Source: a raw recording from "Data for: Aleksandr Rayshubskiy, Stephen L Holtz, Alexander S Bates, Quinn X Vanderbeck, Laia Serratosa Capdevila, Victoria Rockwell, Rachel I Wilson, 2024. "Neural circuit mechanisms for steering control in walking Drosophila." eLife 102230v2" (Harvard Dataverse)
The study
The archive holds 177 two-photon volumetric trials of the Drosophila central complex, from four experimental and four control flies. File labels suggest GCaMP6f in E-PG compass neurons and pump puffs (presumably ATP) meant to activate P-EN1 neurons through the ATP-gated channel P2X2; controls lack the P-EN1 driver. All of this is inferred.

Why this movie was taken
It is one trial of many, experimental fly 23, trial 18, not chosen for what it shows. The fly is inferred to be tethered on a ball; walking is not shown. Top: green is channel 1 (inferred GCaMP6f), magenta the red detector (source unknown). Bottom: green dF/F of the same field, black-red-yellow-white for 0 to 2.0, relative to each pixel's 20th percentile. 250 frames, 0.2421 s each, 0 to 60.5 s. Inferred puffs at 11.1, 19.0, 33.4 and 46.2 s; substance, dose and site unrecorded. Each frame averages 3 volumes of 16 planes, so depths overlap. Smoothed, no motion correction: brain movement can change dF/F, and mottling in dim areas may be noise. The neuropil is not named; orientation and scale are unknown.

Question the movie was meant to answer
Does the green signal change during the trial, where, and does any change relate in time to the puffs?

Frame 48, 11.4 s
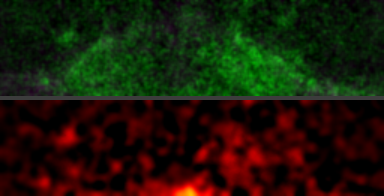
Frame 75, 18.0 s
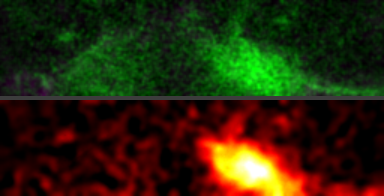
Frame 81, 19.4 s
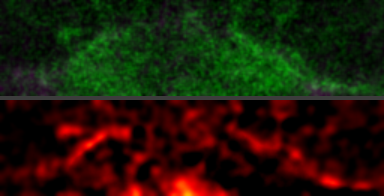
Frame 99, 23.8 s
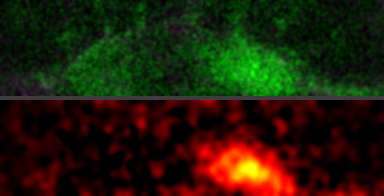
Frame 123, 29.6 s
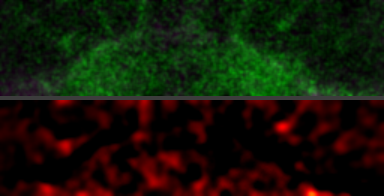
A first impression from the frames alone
E-PG activity reappears at the same midline site after all four puffs and at no other time. Seen: a compact focus appears near the midline at 11.4, 19.4, 34.0 and 46.7-46.9 s, within about 0.3-0.7 s of each inferred puff, and outlasts a brief artefact. It is absent from the long puff-free stretches (24-32 s, 38-46 s, 50-60 s), even when the lobe falls quiet. Known: P-EN input to the ring is offset and should shift an E-PG bump. Inference: the puff may drive a fixed subset of P-EN1 cells, so it imposes one compass position rather than a fixed angular step. The start position was similar each time, so a constant offset from one start predicts the same result.

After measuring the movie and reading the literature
Each puff sends compass activity to one place
After 4 of 4 puffs in this trial the fly's compass signal left one side of its ring-shaped brain structure and reappeared at the same other spot, a behaviour that the authors themselves describe in the Methods of their paper.

E-PG compass neurons carry a bump of activity around the ellipsoid body. In this trial it mostly sits in the right lobe. After 4 of 4 puffs the right lobe dims and a focus appears at the lower midline, cut by the field edge. ROI peaks are 0.33-0.54 after puffs and never above 0.161 elsewhere. Following the tissue leaves dF/F peaks of 0.80-1.44 against at most 0.38 outside, puff-free shifts do not make the focus, and red does not rise with the puffs there.

Could the processing have made it? Averaging depths and volumes and smoothing blur position and time but cannot lock a signal to four puffs. The per-pixel baseline is not the source, since the de-gamma'd green shows it too. The crop does matter: it hides part of the site and may narrow the apparent spread. Out-of-plane movement cannot be tested. The third response builds over about 1.2 s, and after puff 1 activity continues to the left lobe, so the site is a first stop.

Whether the puff imposes a position or adds a fixed step cannot be told from this movie, because its starts are alike. Fly 19 helps. Over 12 puffs, landing angles cluster (R 0.90) more than starts (0.61) or steps (0.60), and 11 of 12 lie within 45 degrees of the mean. But 8 of 12 starts are alike. Of the four others, an imposed site fits 3, one of which began there, and a common step fits none. The misfit, trial 10 puff 1, goes left first and reaches the right about 2.5 s after the puff. Fly 17 agrees in 3 of 3, weakly, since activity is often there anyway. In one control movie landings are no tighter than chance by spread, although a cruder 30-px count, mostly of near-noise centroids, gave 3 of 7. So an imposed position is favoured, at about 0.75, in the two flies that could test it; a fixed P-EN1 subset as cause is untested here.

The source paper already has it. Its Methods say that the bump "tended to jump to the same location in every trial", and that puffs were timed manually to obtain large jumps, which plausibly explains the similar starts. It also confirms ATP on P-EN1 dendrites in the protocerebral bridge and rare jumps in controls. What remains is a small quantification. Green et al. could not be opened.

Verdict: real, reasonably interpreted, already stated by the authors; low interest as a discovery.

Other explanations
1) Constant angular step from similar starts: about 0.15-0.2. Fits movie 18 alone and 8 of 12 fly 19 puffs; manual timing by the authors would favour similar starts. Against: misses the 4 different starts. 2) Brain movement bringing bright tissue into view: under 0.03. The focus survives in-plane tracking and puff-free shifts of similar size do not make it; out-of-plane movement cannot be tested in these averaged frames. Thin outline streaks (e.g. frames 144-145) are motion, separate from the focus. 3) Dye bleed-through into green: under 0.02; no puff-locked red rise in the ROI. 4) Chance spontaneous movement: under 0.02; 4 of 4 after puffs, 0 elsewhere. 5) ATP acting on E-PG cells without P-EN1: under 0.05; only 1 control movie was opened here, but the paper reports that jumps are rare in 4 control flies.

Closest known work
Nearest: PMC12279373 (opened, passages): same data, same finding in words. What is left: only the numerical comparison of landing with start, in a few trials. PMC5440168 (opened, passages): P-EN activation drives E-PG cells in dissected brains; no repeatable landing site in the passages read. PMC10881397 (opened, passages): ATP/P2X2 in the bridge, but in PFL2 cells with behaviour as readout. Green et al. 2017 and 2019, cited by these papers, were not found in the searches and were not read.

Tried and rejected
Motion (tracked ROI, puff-free shifts), dye (red ROI) and chance (circular shift) rejected as causes. Fly 19 slope of landing x on start x was -0.26, r = -0.40; image x is not ring angle, so it was replaced by ring-angle concentration. Measurements that did not help or went against: mean jump size (main 0.092; control 0.004, because noise centroids jump) was dropped as a discriminator; fly 19 t10 landings by image position are loose (SD 42 px); 3 of 7 control landings fell within 30 px of their median, where a rate of 6-19% was expected, though mostly with peaks of 0.18-0.37, near noise, so that 30-px count is not a clean control test; shifts in a check gave 6 of 240 at or above observed, a set that includes the unshifted times. First registration attempt failed and was replaced.

